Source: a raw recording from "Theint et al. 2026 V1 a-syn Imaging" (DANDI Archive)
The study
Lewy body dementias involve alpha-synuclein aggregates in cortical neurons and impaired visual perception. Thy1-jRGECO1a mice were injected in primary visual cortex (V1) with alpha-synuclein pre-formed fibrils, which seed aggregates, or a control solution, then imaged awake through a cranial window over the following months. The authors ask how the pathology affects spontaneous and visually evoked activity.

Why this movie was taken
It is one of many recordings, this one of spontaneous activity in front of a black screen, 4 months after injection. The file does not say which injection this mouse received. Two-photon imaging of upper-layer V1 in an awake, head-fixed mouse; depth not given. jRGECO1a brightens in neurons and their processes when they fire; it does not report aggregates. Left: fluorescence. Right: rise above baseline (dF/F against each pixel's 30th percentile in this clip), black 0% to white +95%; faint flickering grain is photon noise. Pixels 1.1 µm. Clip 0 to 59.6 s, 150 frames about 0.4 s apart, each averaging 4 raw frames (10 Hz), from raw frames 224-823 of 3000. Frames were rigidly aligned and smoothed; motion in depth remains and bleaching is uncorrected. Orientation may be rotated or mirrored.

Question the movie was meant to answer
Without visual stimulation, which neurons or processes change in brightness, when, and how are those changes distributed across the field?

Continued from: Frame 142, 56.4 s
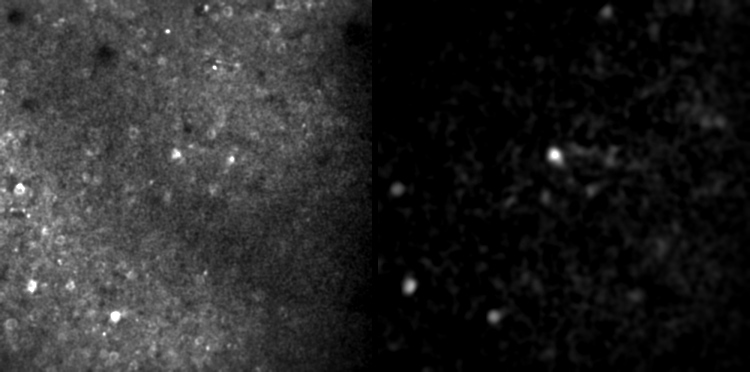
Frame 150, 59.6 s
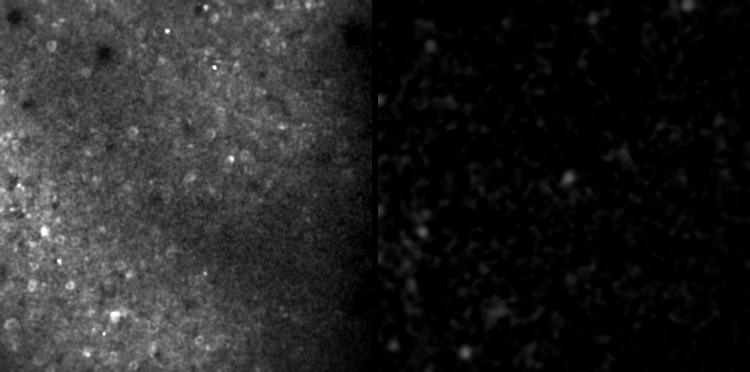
The network quiets for about a second, then one neuron's firing leads into a last small joint rise that fades into weak, scattered activity. By 56.8 s the mid-field neuron is dim, the other strong cells are almost gone and the neuropil is black, yet the left-edge soma holds its signal. That supports real spiking there.

A lower-left neuron, faint at 57.6 s, fires almost alone at 58.0 s and strengthens at 58.4 s, when the upper-right neuron that flared at 48.4 s bursts strongly again, a neighbour rises more weakly and the neuropil brightens, mostly at lower left. The bursting cell's faint ring is visible before and after, favouring a brief burst, and shared synaptic drive is probable. At 58.8 s activity shifts: the upper-right neuron is fading while the bottom-edge neuron that burst at 41.6 s flares strongly, with several weaker cells at lower left and along the left edge. The bottom-edge cell still holds signal at 59.2 s after the others have largely faded.

The resting-bright soma shows only a weak, diffuse rise at 59.2 s, so firing there is uncertain. At 59.6 s only a few somata, including mid-field and lower-edge cells, are weakly raised.

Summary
Upper-layer V1 neurons kept firing sparsely in front of a black screen, presumably driven by recurrent circuits, thalamic input and behavioural state. Spiking admitted calcium, which brightened jRGECO1a in somata. Most flares fell below half within 0.4 s, which fits the fast decay in Thy1-jRGECO1a mice (half-decay under 0.2 s; PMC6181368). Flares that lasted a second or more therefore probably mark continued or tapering spiking.

After a small burst at 0.8-1.6 s, activity passed between scattered cells until about 9 s. Widely separated neurons then became active together at 10.4-12.0 s and again at 15.2-16.0 s. Smaller or regional joint rises came near 5.6, 18.4, 20.8, 29.6, 38.0, 39.6 and 54.4 s, broader ones at 32.4-34.0, 47.2, 48.4-48.8 and 55.6-56.4 s, and a last small rise at 58.4-58.8 s. Between them the network fired cell by cell or was almost silent, as at 9.2, 25.2, 48.0 and 50.8 s.

Shared synaptic drive probably underlies the joint rises: neuropil brightened across the whole field when more somata were active. Arousal is a possible source. Tissue movement in depth probably inflated some rises, mainly at 10.8-11.6, 15.2 and 32.4-33.6 s. Background fluorescence drifts down by about 8% over the clip, so bleaching may exaggerate the late quiet.

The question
The movie answers partly. Of roughly 60 clearly active somata spread across the field, usually none to three were strongly raised at once, rising to eight or nine in joint episodes. That is more clustering than independently shifted traces give. The clearest cases were already visible while quiet: the resting-bright lower-left soma (strongest at 0.8-1.2, 15.2-15.6, 20.4 and 56.0 s), the mid-field ringed neuron (12.8-13.2, 32.0-32.4, 45.6-46.4 s), a lower-left ringed neuron (43.2-44.0, 46.8, 56.0 s) and two upper-left neighbours. The bottom-edge burst at 42.0 s shows nearly isolated activity.

The neuropil rises and falls by up to about 10% within a frame or two. The background varies by a similar amount in another mouse whose recording moved little, and several rises here occur with rings in their usual pattern, so much of the signal is probably real input to dendrites and axons; neuropil coherent over at least 200 µm is known in V1 (PMC5519560). One process, probably a dendrite, lit up with its cell body at 47.6 s; other processes merged into the haze. Exact counts and synchrony below 0.4 s remain uncertain. One mouse of undisclosed injection cannot show any effect of alpha-synuclein.

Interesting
1. Joint episodes recruit changing sets of neurons, with a few repeat members. This could mean that a common state signal biases the population while local circuits decide who fires. I am fairly sure that cells co-activate, but unsure of the cause; in darkness locomotion engages only about 28% of V1 excitatory neurons (PMC5030095). Pupil, running and face recordings, with a calcium-independent second fluorophore to correct for depth, would test it.

2. An upper-left neuron and one in the lower-left corner, about 330 µm apart, brightened together in seven episodes (10.8, 13.6, 16.4, 26.8, 29.6, 32.4 and 38.0 s), and the corner cell never flared clearly without the other. The upper-left neuron was less tied to its immediate neighbour, which flared without it at 24.4 s. Repeating spontaneous ensembles are known in mouse visual cortex (PMC8376248), so shared input is plausible. My confidence is moderate, because some of these moments coincide with movement, though 38.0 s does not. All 3000 raw frames would show whether the pairing lasts.

3. The resting-bright soma bursts repeatedly, whereas several small bright spots barely change. The soma may have high indicator expression or elevated resting calcium; the spots may be lysosomal indicator. I am fairly sure of the difference in behaviour, not of its cause. Lifetime imaging with a calcium-sensitive probe would test resting calcium, and matched LAMP1 staining would test the spots.

